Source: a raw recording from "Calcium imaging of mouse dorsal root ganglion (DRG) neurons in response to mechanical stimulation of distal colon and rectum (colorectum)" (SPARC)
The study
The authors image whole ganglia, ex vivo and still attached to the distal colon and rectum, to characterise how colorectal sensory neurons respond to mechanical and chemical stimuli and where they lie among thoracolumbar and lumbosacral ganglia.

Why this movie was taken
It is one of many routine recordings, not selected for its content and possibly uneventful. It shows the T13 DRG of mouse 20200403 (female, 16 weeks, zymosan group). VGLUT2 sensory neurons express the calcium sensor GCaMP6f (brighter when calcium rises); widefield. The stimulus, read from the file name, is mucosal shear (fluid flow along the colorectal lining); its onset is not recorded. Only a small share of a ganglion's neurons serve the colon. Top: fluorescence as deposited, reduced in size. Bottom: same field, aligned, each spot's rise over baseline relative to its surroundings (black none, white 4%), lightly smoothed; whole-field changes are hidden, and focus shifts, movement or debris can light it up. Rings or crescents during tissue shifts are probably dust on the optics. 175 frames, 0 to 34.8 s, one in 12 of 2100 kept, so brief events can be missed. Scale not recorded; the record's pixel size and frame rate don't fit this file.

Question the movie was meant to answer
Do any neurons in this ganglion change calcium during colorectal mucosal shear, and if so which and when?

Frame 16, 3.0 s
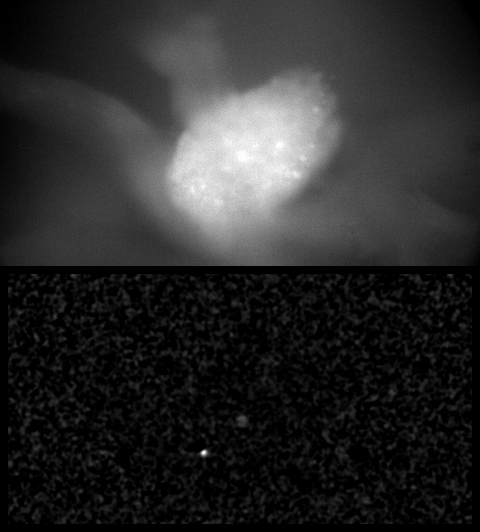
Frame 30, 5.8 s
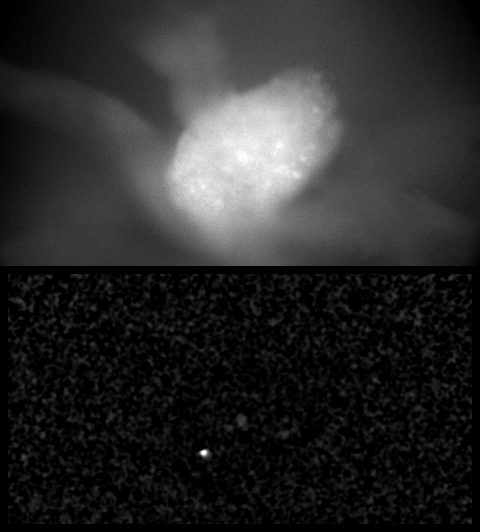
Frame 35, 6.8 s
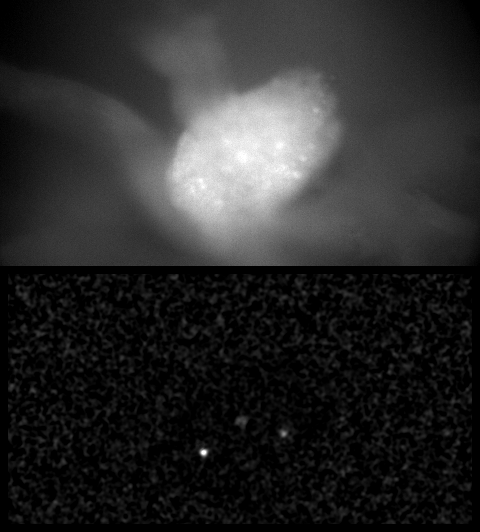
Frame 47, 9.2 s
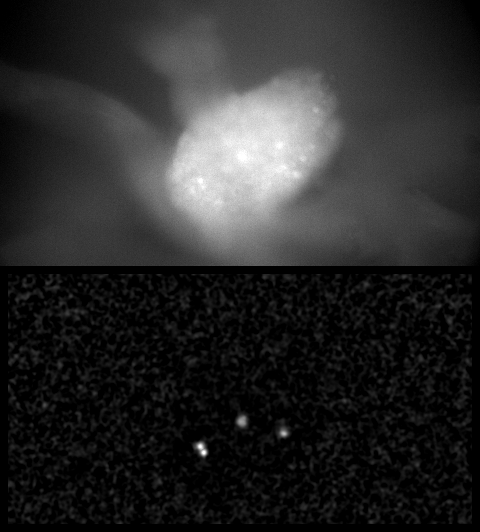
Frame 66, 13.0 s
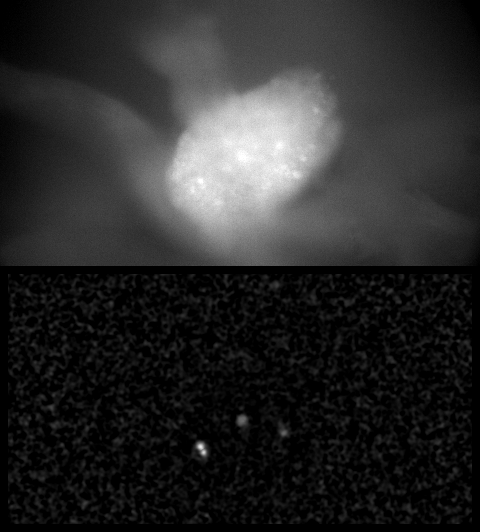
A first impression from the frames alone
Two neighbouring neurons are active together twice, in the same order: the same cell starts first and stops first both times. Seen in frames: the first cell lights at about 2.0-2.6 s and its neighbour at 6.5-7 s. The first fades at 16-17 s and the neighbour at about 22 s. After a pause the first returns at 25-25.8 s and the neighbour at about 26 s. The first is lost by 30.6 s, while the neighbour lasts to about 32 s. They keep two separate peaks, and their brightness moves in opposite directions at 26.8-27.6 s. Established: increased glial gap-junction coupling between neighbouring DRG neurons is reported after colonic inflammation, and this mouse is in the zymosan group. Inference: the repeated order fits a lead-follow relation, either coupling through satellite glia or adjacent afferents with different thresholds. The lag shrinks from over four seconds to about one, as if the neighbour were primed the second time. Independent discharge remains possible, because two bouts are few.

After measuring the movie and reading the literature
Neighbouring gut-sensing neurons fire twice, without a proven lead
Two touching sensory nerve cells in a mouse ganglion each switched on twice; one clearly started first only the first time, and the second time they started too close together to say which led, so these two events do not show that one cell drives the other.

What cannot be tested comes first: there is no coupling block, no repeated shear trial in this focal layer and no stimulus record, so no cause can be shown. The count is one pair of cells, in one movie, with two bouts.

The two cells are real. Their footprints sit about 7 display pixels apart, each rises 12-13%, and tissue movement is too small to make either signal. They touch in projection; depth is unknown.

The repeated order is half confirmed. The lower cell, A, stops first in both bouts. It starts first clearly in one: it leaves baseline at 1.4-1.8 s and the upper cell, B, at about 6.4 s, with midpoints 4.4 s apart. At the second start the midpoint lag is zero within about half a second; the foot of the rise and a threshold rule lean to A by 0.2-0.45 s, within error. The shortened lag, and B being 'primed', thus rest on a second number that is not resolved. B's brightest pixels are clipped, so its plateau is not evidence of constant firing.

B's first start does not need A. Two cells 50 and 84 pixels away start at 5.8 s, so three of four clearly active cells start within 0.6 s. These steps exceed all 300 control sites. I infer that shear began near 5-6 s, because tissue movement follows the published four-step protocol in all three distension movies and steps at 27.4 s in both T13 shear movies. The clock is soft here: onset in this movie is a drift, read between 5.4 and 15.2 s by region. One of the two comparison cells is partly clipped and has a small earlier blip. A, meanwhile, was high for about 3.5 s with B near baseline, and the two traces do not correlate overall (r = -0.09). Both cells are silent in two same-layer distension movies. Two other close pairs there start 7 and 18 s apart, though one correlates at 0.40.

The second start speaks the other way. A and B restart almost together near 25 s while the two distant cells do not. Random timing gives such a near-match in about 11% of draws under a crude model; a shared gut event or local coupling could give it too.

The nearest papers I opened report clustered firing of adjacent neurons after nerve injury and raised dye coupling after DNBS colitis. Coupling is therefore plausible in general, but this pair does not show it. The passages I read of the group's own paper do not treat neighbour timing. Repeated same-layer shear at full frame rate, in zymosan and saline mice, would test whether the joint restart recurs.

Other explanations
1) Chance overlap in bout 2: two A starts and two B starts thrown at random over the movie give a pair within 0.5 s in 11% of draws (crude, uniform model). About 40% for bout 2.
2) Shared peripheral input in bout 2 (overlapping receptive fields, a local gut contraction): for - near-joint restart; against - no gut record, and C and D do not join. About 40% for bout 2.
3) Coupling through satellite glia or between neurons: for - adjacency, zymosan group, raised dye coupling in DNBS colitis (PMC4602093), near-joint restart, and C and D not joining; against - A was high for about 3.5 s in bout 1 with B at 1-2%, B stayed high about 7 s after A fell, overall r = -0.09, lags differ. About 15% for any coupling; a fixed lead-follow relation about 5%.
4) One moving cell, motion, focus or light bleeding between the two: against - separate footprints, shift test, unmixed fits. Below 3%.
5) 'Priming' of B by A: only two lags, the first explained without A and the second not different from zero. About 5%.

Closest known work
Nearest opened: PMC12140901 (keyword passages): adjacent DRG neurons fire together after nerve injury, linked to vessel movement; evoked in 6 of 7 isolated injured ganglia, 0 of 8 normal. Same: neighbours active together ex vivo. Differs: nerve injury, clusters averaging 10.5-21 cells, simultaneous. PMC4602093 (opened in part): DNBS colitis raises glial coupling in mouse S1 ganglia and neuron-neuron coupling from 0.7% to 12.1%; dye coupling, not activity; not zymosan or T13. PMC7991386 (opened in part): same rig and stimuli, cells classified singly. PMC6513768 (keyword passages): same assay in L5-S1; mucosal cells answer shear and not distension, and do not cluster in L6. PMC11024818 (keyword passages): satellite glial calcium mostly not time-locked to neuronal firing; time-locked responses exceeded chance after CFA or nerve injury only with repeated suprathreshold stimulation. PMC5017920 and PMC8776619 could not be opened; titles only, so leads. What is left as new: one near-joint restart of two touching neurons under gut shear, too little for a claim.

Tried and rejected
Motion/focus as cause: rejected by synthetic shifts and 300 control sites. Clipping as cause of the order: masked refit leaves bout 1 unchanged and bout 2 a tie. One moving cell: rejected. S1 shear movie as replicate: crescents, edge noise and registration jumps, not used. Sharp shear-onset step in the main movie: not found, only a drift, so my earlier onset time was loosened. Adjacent-pair control: two other pairs within 17 px in the same-layer distension movies. (242,155)/(247,167) in Lyr2_2 start at 21.6 and 28.8 s, r = 0.40; (269,109)/(269,124) in Lyr2_4 start at 26.0 and 7.8 s, r = -0.51. Neither pair starts together, but box traces share some light, r = 0.40 is not zero, and two pairs are few.
Could data preparation produce it? Keeping 1 frame in 12 (0.2 s) cannot make a 4.4 s lag but limits bout 2's order and hides brief spikes. The lower panel is smoothed in time and capped at 4%, which shifts apparent starts; my traces use the upper panel, reduced and 8-bit with clipping. Widefield projection can overlay cells at different depths, so 'touching' is in projection only. Full-rate frames and a saline shear movie were not examined.

